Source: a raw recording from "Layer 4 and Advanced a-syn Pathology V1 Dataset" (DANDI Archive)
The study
Alpha-synuclein preformed fibrils, which seed Lewy-like aggregates, were injected into mouse primary visual cortex (V1), and neuronal calcium was imaged there in vivo, in layer 4 at 3-6 months and in another mouse line at an advanced stage.

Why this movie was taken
It is one of many runs collected to follow V1 activity after injection. It shows live Scnn1a-Cre:GCaMP8s mouse 1844, 4 months after injection; the file does not say whether it got fibrils or was a control. The run is labelled DG, read as drifting gratings; stimulus times are not stored. Two-photon GCaMP8s, mainly in layer 4 excitatory neurons, brightens when they fire and does not label aggregates. Left: fluorescence, fixed contrast. Right: same field, dF/F above each pixel's 30th percentile in this clip, black 0% to white +64%; decreases are not shown, fine speckle is noise and embossed edges are motion. Raw rate 10 Hz; four raw frames averaged per movie frame (0.4 s), so fast events are blurred. The clip is 0-59.6 s, raw frames 538-1137 of 1500, rigidly aligned and smoothed; bleaching is not corrected. Scale not recorded; orientation may be rotated or mirrored.

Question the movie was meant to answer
What calcium activity, if any, do the labelled V1 cells show during this run, and how is it distributed across the field and over time?

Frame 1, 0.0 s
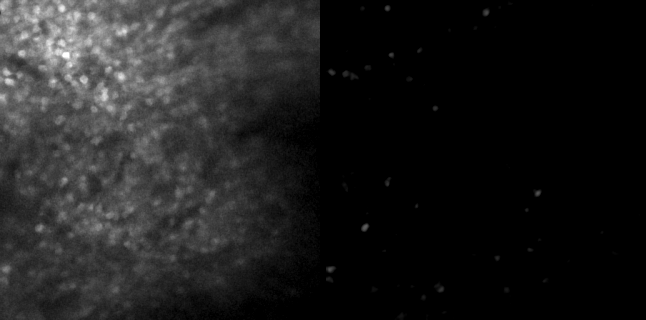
Layer 4 excitatory neurons of mouse V1 are firing sparsely as the clip opens. These small, densely packed cells are the main cortical target of visual input from the thalamus. They combine it with input from neighbouring layer 4 cells, under control by local inhibitory neurons, and pass the result mainly to layer 2/3. When one spikes, voltage-gated channels admit calcium, GCaMP8s binds it and brightens, and the signal fades as calcium is pumped out and the sensor releases it.

Resting fluorescence shows many crowded somata, brightest in one region and fading toward the opposite side; expression, depth or optical access could cause this gradient, so it is no map of activity. The dark bands are probably blood vessels or their shadows.

Against this crowd, only two to three dozen compact, soma-sized spots rise above their own baseline, most of them weakly. They are scattered, including in dimmer tissue, with no synchronous wave. That fits selective firing, since V1 cells are typically tuned to particular orientations and positions, but without stimulus times spontaneous firing is equally possible. The tissue as a whole opens about 13% below its clip baseline, so this is a shared low point at which weak firing would not show. The run can test whether this sparse pattern persists or gives way to shared events. It cannot reveal aggregates, or whether this mouse received fibrils.

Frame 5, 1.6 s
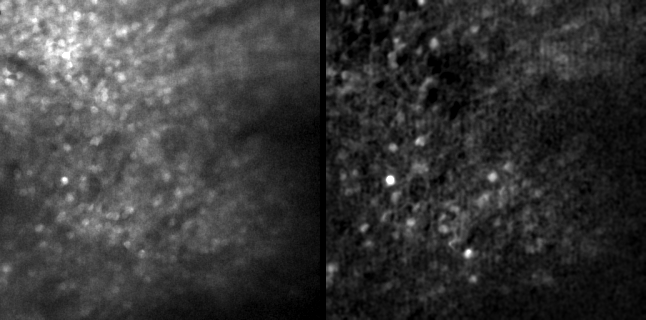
A few layer 4 neurons now fire strongly while the surrounding tissue brightens with them, so the opening sparse pattern has gained a broad, shared component. One soma brightens by 0.8 s, then reaches the top of the dF/F scale at 1.2 s and stays there at 1.6 s. This probably reflects a burst of spikes, with calcium entering faster than the cell clears it. A second soma rises from 1.2 s, and several weaker ones join by 1.6 s, while some of the opening spots have faded.

The weak, diffuse rise begins around 0.8 s and spreads over much of the field without a clear travelling front. It could be neuropil: dendrites and axons of many labelled cells, sharing visual drive or a change in arousal. However, embossed cell edges and softened somata in the brightest region show that the tissue moved, so a focus shift may contribute. The isolated, compact cells are the firmer evidence of firing.

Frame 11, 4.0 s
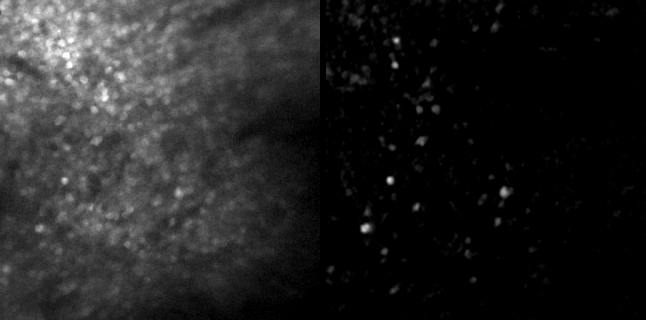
Layer 4 firing is passing from one small set of cells to another, with some neurons active throughout. The soma that was already strong at 1.6 s stays at or near the top of the scale until about 3.2 s, then weakens. Repeated spiking probably keeps replacing the calcium it clears, though saturation hides any early decline. The second strong soma of the previous note fades by about 2.8 s. Meanwhile another cell builds from 2.0-2.4 s to a peak near 3.2-3.6 s, and a third turns on abruptly at 3.6 s, far from it. Such staggered timing suggests differing inputs or tuning rather than one shared volley.

The diffuse signal fluctuates, then drops almost everywhere between 3.6 and 4.0 s, by 11-15% of local fluorescence in bright and dim tissue alike, while active somata remain. Uniform background light would remove the same amount everywhere, yet the densest tissue loses about four times as much as the dimmest. The cells' outlines do not change with the drop, so a focus shift has little support. A shared fall in neuropil activity is the likelier reading, though a brief change in excitation light could look similar.

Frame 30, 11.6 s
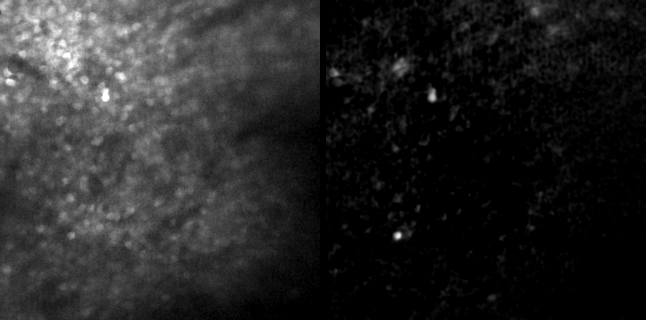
Layer 4 firing turns over again: most cells active at 4.0 s have faded by 5.2 s, and a different few take over. One soma in the densely labelled region is active by 6.4 s, peaks near 8.0 s and has weakened by 10.4 s. A second, not far off, is strong by 8.0 s, dips a little at 8.8-9.6 s and returns to the top of the scale by 10.0-10.4 s; renewed spiking could do this, but the shared signal is recovering at the same time and may account for part of it. A touching neighbour then brightens with it. Shared input could explain the pairing, though signal overlap could contribute. A distant soma has also switched on by 10.4 s and is still bright at 11.6 s.

The diffuse signal recurs at 6.4 and 10.4 s, nearly vanishing at 8.0 s between them. At 10.4 s it is patchy, and by 11.6 s it persists mainly on one side. This unevenness makes a simple change in background light less likely and keeps neuropil activity possible, but slight softening and curved cell edges at 11.6 s show that movement still contributes.

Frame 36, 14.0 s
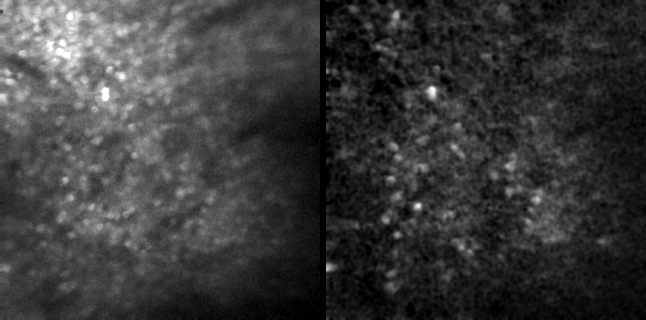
Layer 4 activity shifts from a few strong cells to a larger, weaker group in the middle of the field. The distant soma, bright until 12.0 s, drops sharply by 12.4 s and stays weak, probably because spiking slowed and calcium clearance took over. The touching pair fades more gradually. Meanwhile one mid-field cell rises at 12.4 s, a nearby cell peaks at 12.8 s, and another strengthens through 13.2-13.6 s. This staggered recruitment suggests cells with different inputs or tuning, although local recurrent excitation could help.

By 14.0 s many somata are up at once and the touching pair is bright again, now mainly in its other half, over a diffuse rise that was nearly absent from the dimmer side at 12.8-13.2 s. From 13.2 s fluorescence grows by about 10% in the densest tissue, 14% mid-field and 27% in the dimmest. Cells in the densest region gain no contrast as this happens, so a focus shift is an unlikely main cause. Shared drive adding cells and neuropil together is likelier. The dark spots there were at baseline before the rise too, and are probably quiet cells outlined by brighter neuropil.

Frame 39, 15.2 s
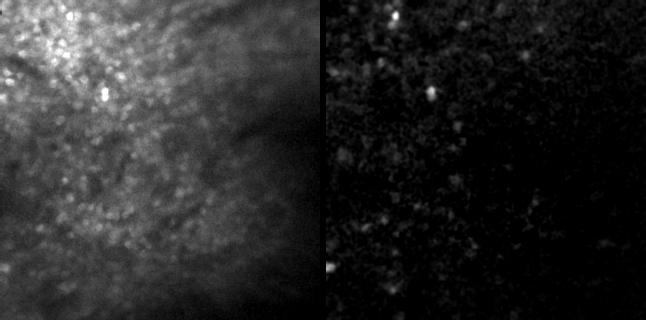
The larger mid-field group of layer 4 cells falls quiet again, leaving a few persistently active neurons. The group's strongest soma dims stepwise from 14.0 s and is barely above baseline by 15.2 s; a nearby one, sharper at 14.4 s, fades with it. Decay over about a second fits spiking that slows or stops while calcium is pumped out and GCaMP8s releases it.

The touching pair stays bright, and a soma in the densely labelled region strengthens by 14.4-14.8 s and remains high at 15.2 s, with a weaker neighbour now up beside it. Their persistence shows that firing did not stop everywhere, probably because these cells still receive effective input.

The diffuse signal falls sharply by 14.8 s, most completely on the dimmer side. By 15.2 s fluorescence is down about 19% there but only 4% in the densest region, where active cells hold the average up. The cells' outlines match well throughout, so waning neuropil activity is the likeliest cause. Embossed edges at 14.8 s show small sideways movement, which shifts light between neighbouring points but would not dim the whole field.

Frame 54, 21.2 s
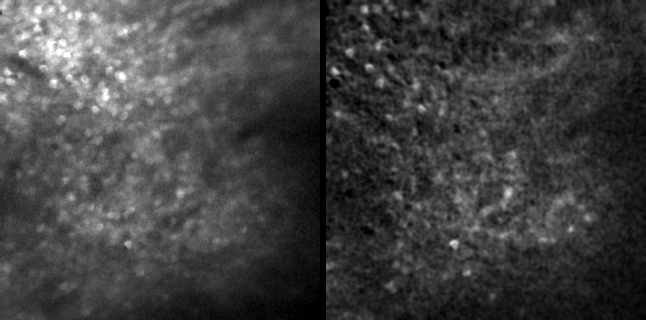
Layer 4 firing moves from the cells active at 15.2 s to a new cluster on the dimmer side of the field, after a brief near-silence at 16.0 s. Then almost every soma and the diffuse signal drop below baseline together, while the strong soma in the densely labelled region stays near the top of the scale; a shared pause in drive that spares this cell is plausible. The touching pair weakens at that point and is faint by 17.2 s, as expected if its spiking wanes. The strong soma is still high at 18.4 s and fades by 20.0 s.

In the new cluster, one cell is strong by 17.2 s and stays up through 19.2 s, probably through repeated spiking. As it weakens at 20.0 s, a close neighbour that was faint at 18.4 s matches it, then exceeds it at 21.2 s. Local excitation could link them, but different tuning to a changing stimulus would give the same sequence.

Diffuse signal nearly vanishes again at 20.0 s and is widespread at 21.2 s, when an isolated soma also brightens. The tissue is displaced sideways then, by less than a soma's width, which explains the embossed edges. Such a shift would not brighten the whole field, so shared neuropil activity is the likelier source of the rise.

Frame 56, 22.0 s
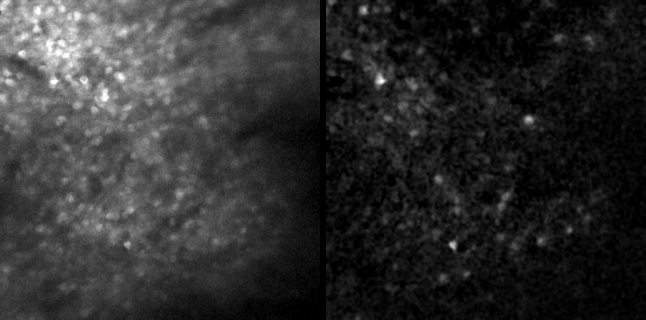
Layer 4 returns to sparse firing as the widespread rise at 21.2 s collapses, leaving a few active somata on a quieter background. The isolated soma that appeared at 21.2 s peaks at 21.6 s and stays bright through 22.0 s, after most of the diffuse signal has gone, which fits sustained spiking.

Other neurons change on their own schedules. A soma near the dark, vessel-like band emerges as a blurred spot at 21.6 s and is compact and brighter at 22.0 s, while one in the densely labelled region becomes strong only at 22.0 s. A mid-field cell is already weakening by then. This staggered turnover probably reflects differing inputs or tuning.

The diffuse loss takes 0.8 s and removes about 5% of fluorescence in the densest region, 10% mid-field and 16% in the dimmest tissue. A fall spread over that time fits declining neuropil calcium. The sideways shift seen at 21.2 s has also relaxed, so the embossed pattern goes with it, but that alone would not dim the field.

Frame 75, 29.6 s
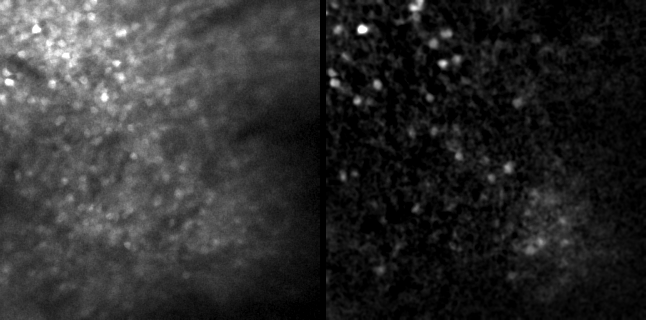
Layer 4 now shows two timescales: a mid-field group stays intermittently active while other neurons take turns at strong firing. In the group, one cell peaks at 23.2 s and remains weaker through 28.4 s. A close neighbour, barely visible at first, gradually becomes the stronger of the two by 28.4 s. This handover may reflect different tuning to shared, changing input, though local excitation could contribute.

Elsewhere, two somata in the densely labelled region are strong at 24.4 s. The one beside the vessel-like band weakens by 27.2 s and is back by 28.4 s, probably through renewed spiking. Between these, at 27.6-28.0 s, the diffuse signal and nearly all other somata fall to or below baseline together, yet one soma saturated since 27.2 s stays bright through the pause. It fades as a cluster nearby, including one very bright cell farther into the dense tissue, rises at 28.4-29.6 s.

The diffuse signal is almost absent from the dimmer side at 24.4 s but ends as a confined patch there, with several weak somata inside. That favours local neuropil and cell activity over a uniform background change; slight movement at 29.6 s would not produce so local a patch.

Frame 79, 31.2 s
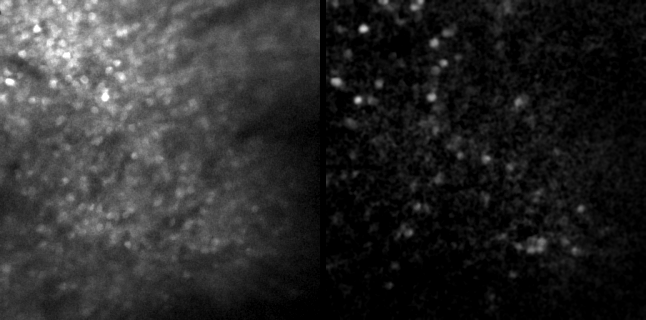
Local layer 4 activity on the dimmer side narrows from a diffuse patch to a compact group of neurons. Two somata in the patch at 29.6 s become several touching bright spots by 30.4 s and persist through 31.2 s, probably because spiking continues there. The surrounding glow instead fades over about a second, nearly gone by 31.2 s. This decay supports waning neuropil activity, although out-of-focus cells could add to it; the somata's persistence argues against a simple loss of focus at that spot.

Mid-field, the brightest cell weakens steadily from 29.6 s as a nearby neighbour brightens at 30.4 s and overtakes it by 30.8 s, another handover that could reflect different tuning. In the densely labelled region, the very bright soma stays saturated or nearly so until 30.4 s, then declines, while another strengthens from 30.4 s and holds. Stretched somata at 30.0 s show brief movement, so these slower changes, lasting beyond it, are the firmer evidence of firing.

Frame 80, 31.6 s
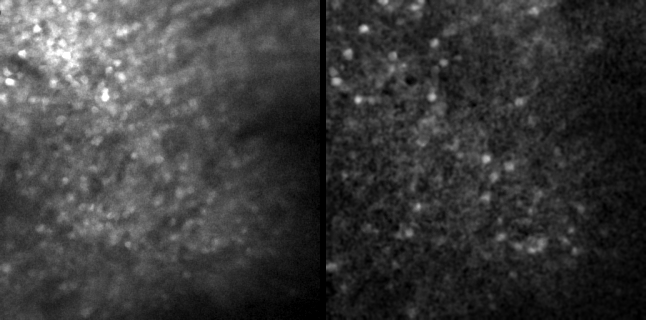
Layer 4 adds several mid-field neurons to its active set as a broad, weak rise returns across most of the field. Two mid-field somata already active at 31.2 s brighten further. A third, between and just beside them, appears within this 0.4 s step, and a fourth nearby strengthens. Spiking that starts or speeds up in neighbours sharing input is probable, because their rise stands out from the background while another close cell fades.

In the densely labelled region, one soma that was barely visible becomes distinct and another loses its signal, yet several strong cells there hold or dim only slightly. The touching group on the dimmer side also persists.

The diffuse rise adds 8-10% to fluorescence in dense, mid-field and dim tissue alike within 0.4 s. The tissue is unusually still and the cells keep their outlines, so a focus shift is unlikely. Because bright tissue gains most in absolute terms, uniform background light does not fit either; neuropil responding to shared drive is likelier, though a change in excitation light is not excluded. A dark spot among the dense-region somata did not change as the tissue around it brightened, and is probably a quiet cell.

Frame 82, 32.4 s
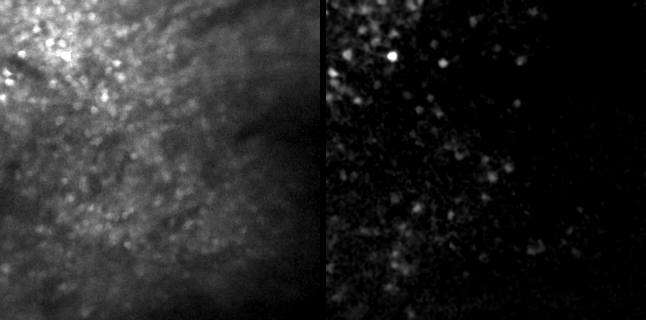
Layer 4 returns to sparse firing as the broad rise at 31.6 s collapses, while one neuron in the densely labelled region fires strongly. That soma, only weakly active at 31.6 s, saturates the scale by 32.0 s and stays there at 32.4 s, which fits a burst of spikes loading calcium faster than the cell clears it. A nearby soma also strengthens against the falling background.

Mid-field, the brightest cell drops within 0.4 s, while the neuron that had just appeared beside it becomes the strongest at 32.0 s and remains visible at 32.4 s, probably because it keeps firing. The touching group on the dimmer side fades to faint spots, probably because spiking wanes.

The diffuse loss is near-total on the dimmer side, where fluorescence falls about 18% in 0.8 s, against 8% in the densest region, which keeps more weak glow and active cells. Falling neuropil activity is the likeliest cause, since the tissue shows little displacement over these steps.

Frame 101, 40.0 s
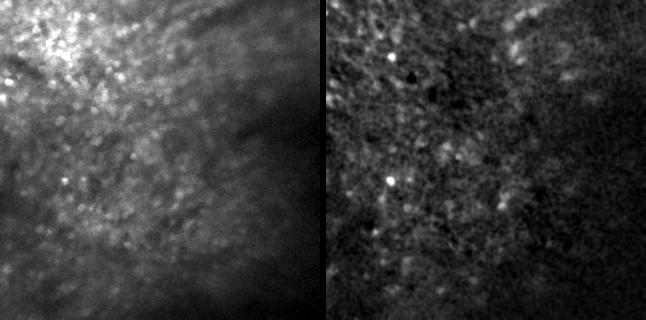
Layer 4 passes through a quiet spell, then a different set of neurons takes up firing. At 34.8 s the diffuse signal and most active somata are near baseline, though a handful of weak cells remain; a shared reduction in drive is plausible, because cell outlines stay distinct and well matched. The soma that saturated at 32.4-33.6 s falls to a weak spot by 34.8-35.2 s, saturates again by 35.6-36.0 s and is still strong at 40.0 s, probably as spiking slows and then resumes.

By 36.0 s another soma in the labelled region is saturated too, but it fades by 38.8 s. Mid-field, one cell leads at 36.0 s, its close neighbour overtakes it by 37.6 s, and both weaken by 40.0 s. A separate neuron then saturates, having shown little at 38.8 s. It is the same cell that dominated the opening seconds, at 1.2-3.6 s, so a neuron quiet for half a minute can be strongly driven again.

A broad rise accompanies it at 40.0 s. Dark spots among the dense-region somata are unchanged from the previous frame, so they are probably quiet cells outlined by brighter neuropil. Smeared cells on the dimmer side do show some movement, but it would not brighten the whole field.

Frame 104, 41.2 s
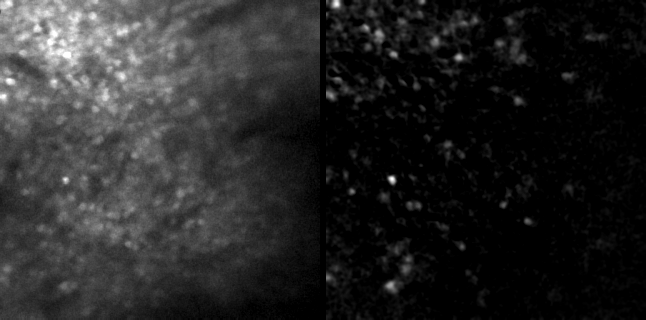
Layer 4 returns to sparse firing as the broad rise at 40.0 s drains away, but one mid-field neuron keeps firing strongly. That soma holds at or near the top of the scale through 41.2 s while the weaker group nearby fades, so continued spiking is likelier than one brief burst, although saturation and slow calcium clearance can mask a pause.

Other neurons turn over. In the densely labelled region, the soma strong at 40.0 s falls to a weak spot by 40.8 s, as expected if its spiking slows. Another flares at 40.4 s and dims by 41.2 s, and a third becomes distinct at 40.8 s and persists. Far from them, in dimmer tissue, a soma builds from 40.4 s and stays bright, also clear in resting fluorescence.

The diffuse signal falls in steps over 1.2 s, by 10-14% of fluorescence in every region, as expected if neuropil calcium is waning. Embossed edges at 41.2 s mark one of the larger sideways shifts of the tissue, which can distort small spots then but does not account for a loss spread over the whole field.

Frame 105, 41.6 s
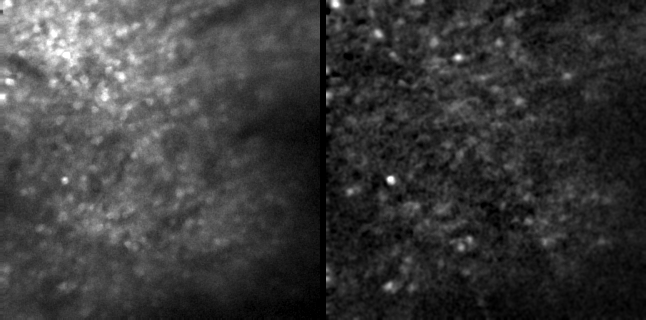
Layer 4 keeps its few strongly active neurons while a weak, shared rise returns across most of the field within 0.4 s. The saturated mid-field soma does not change, and two strong cells in the densely labelled region also hold, so their firing probably continues independently of the broad event. A soma that was faint at 41.2 s is now part of a small cluster of bright spots, which could be neighbours starting to spike on shared input. Other weak somata, including an adjoining pair, blur or sink into the glow.

The rise is proportionally largest in the dimmest tissue, where fluorescence gains about 22%, against 14% mid-field and 8% in the densest region; the dF/F view damps dim tissue and hides this. Uniform background light would also be strongest there in proportion, but it would add the same amount everywhere, and the densest tissue gains almost twice as much light as the dimmest. A shared rise in neuropil calcium fits better, perhaps making up more of the signal where few bright somata lie. Some movement persists, so part of the new cluster's outline may be smear.

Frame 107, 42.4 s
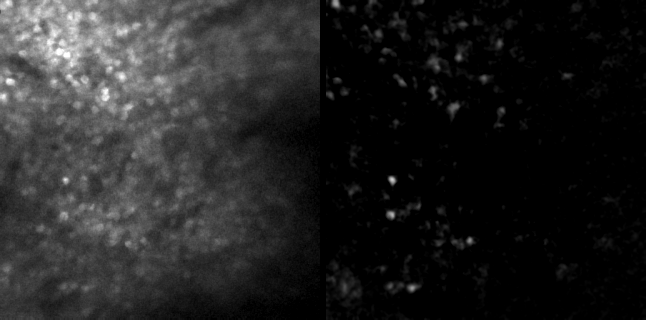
Layer 4 drops back to sparse firing, while the longest-firing mid-field neuron finally weakens. That soma is still saturated at 42.0 s and clearly dimmer by 42.4 s, probably because its spiking slows and calcium clearance catches up. A neighbour that was only a weak, blurred spot at 42.0 s now nearly matches it and is also distinct in resting fluorescence, so it is probably starting to fire, helped by sharper focus. In a close pair in dimmer tissue, the stronger signal passes from one cell to the other by 42.0 s and stays there, another handover that could reflect different tuning.

The shared rise persists through 42.0 s, with a local glow around the small cluster, then vanishes almost everywhere within 0.4 s, taking 10-16% of the fluorescence. Somata smeared at 42.0 s sharpen at the same moment, so the tissue did move. But smearing within the plane spreads light rather than adding it, and equally abrupt losses came earlier without it, so falling neuropil calcium remains the likelier main cause. The irregular shapes of several remaining signals make them weaker evidence of firing.

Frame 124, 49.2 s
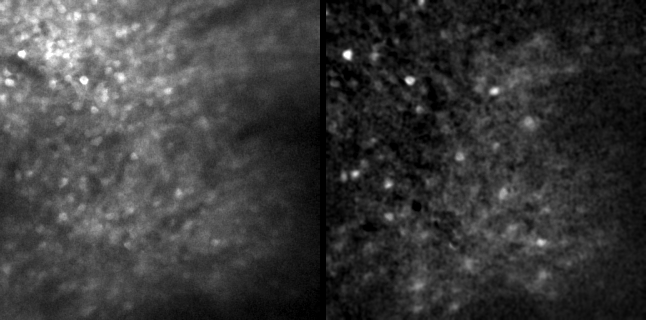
Layer 4 keeps rotating its active neurons, sinks twice into near-silence, then regains scattered firing with a broad rise. The longest-firing mid-field neuron weakens by 43.6 s, while the nearby one that had joined it stays active through 46.8 s and gains a bright companion then. In the densely labelled region, one soma is strong at 45.6-46.8 s, falls at 48.0 s and returns near the top of the scale at 49.2 s. A soma beside the vessel-like band, faint in the lull, now saturates too; renewed spiking is probable.

At 44.0-44.4 s and again at 47.2-48.0 s the diffuse signal disappears and nearly the whole field drops below baseline. A few somata stay up in the first lull, and almost none in the second. Cell outlines remain distinct and well matched, so a shared drop in drive is plausible. The rebound at 49.2 s is patchy and strongest outside the dense region, consistent with neuropil calcium.

The cell-sized dark spot mid-field, present at 46.8 s and deeper at 49.2 s, lies at a neuron that was active on and off for most of the first 45 s. It has probably now fallen silent, below the baseline its own earlier firing had set.

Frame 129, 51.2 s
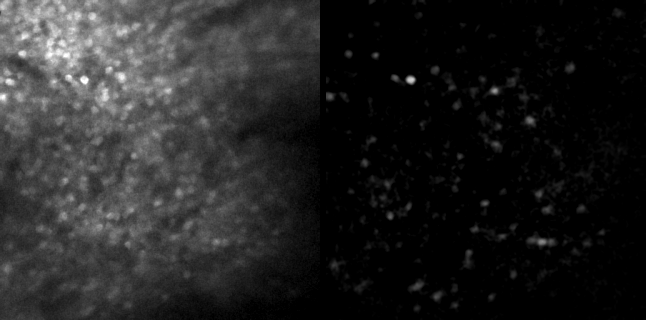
Layer 4 hands firing from one soma to a small local group, then loses most of its shared background signal while scattered cells stay active. The neuron beside the vessel-like band weakens by 49.6 s and is faint by 51.2 s, probably because its spiking stopped. The strong soma in the densely labelled region instead saturates by 49.6 s and remains the brightest cell at 51.2 s, so its firing probably continues longer.

In dimmer tissue, a row of weak cell-sized signals appears at 50.0 s. An already active soma there gains a touching neighbour that matches it by 50.4 s, then both fade. Shared input could recruit them together. The row lies along one line, so brief motion during scanning could have helped it appear, but its persistence for over a second favours activity.

The weak field-wide signal at 50.4 s carries faint regular stripes, which are instrumental, but they are small beside the rise itself. Its loss by 51.2 s removes 9-14% of fluorescence in every region, much like earlier losses, so falling neuropil activity is again plausible. About a dozen somata remain up at 51.2 s, so this is a quieter background rather than silence.

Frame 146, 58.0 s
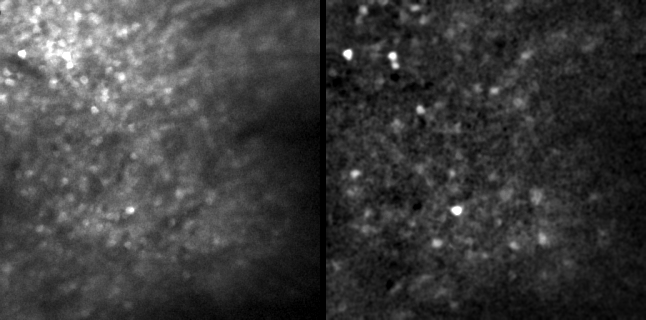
Layer 4 falls almost silent at 51.6 s, recovers gradually, then a few neurons begin firing strongly. At 51.6 s nearly the whole field is below baseline and one dense-region soma is the only clear signal, so a shared pause in drive is plausible. That soma wanes through 52.4-53.6 s, probably because spiking slowed or stopped. Weak scattered activity returns first, and by 55.6 s another soma saturates, only to be nearly gone at 56.8 s; it is the cell that also saturated near 36 s.

Nearby, one member of a close pair is active at 55.6 s. Its neighbour, the soma that fired strongly through 36-40 s, joins by 56.8 s, when both saturate, then remains the brighter at 58.0 s. Different tuning to shared input could explain this handover. The soma beside the vessel-like band strengthens again and stays bright, while a mid-field cell, weak at 56.8 s, saturates by 58.0 s. These returns suggest that the same neurons are driven repeatedly.

The strongest cells stay bright at 56.8 s although the diffuse signal almost vanishes, so they do not depend on it. Its return at 58.0 s comes while the tissue is exceptionally still, which favours neuropil calcium over movement; the dark spots there are probably quiet cells.

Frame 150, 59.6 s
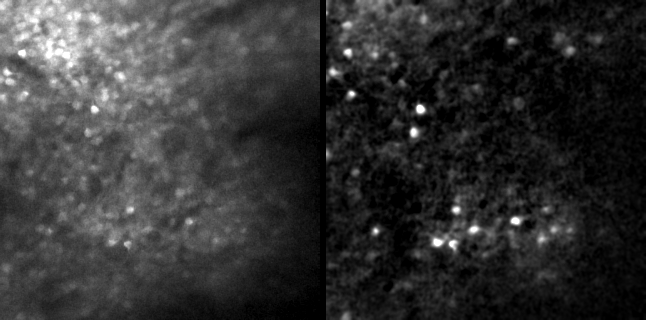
Layer 4 ends the clip by recruiting a local group of neurons as its previously strongest cells wane. The saturated mid-field soma dims from 58.8 s, probably because its spiking slows, and the close pair in the densely labelled region fades. Around the waning mid-field cell, several neighbours that are weak or absent at 58.8 s emerge at 59.2 s and become compact and bright by 59.6 s. Farther away, one neuron saturates by 59.2 s and a second beside it follows 0.4 s later.

Shared visual input or local recurrent excitation could link these cells. The mid-field glow stays confined to their surroundings, which favours local neuropil calcium over a background change. However, a streak there at 59.2 s and one curved soma at 59.6 s could reflect movement.

Over the minute, firing stays sparse and keeps changing membership, with brief local groups and lulls. Without stimulus times, tuning remains a guess, and the activity does not show whether this mouse received fibrils.

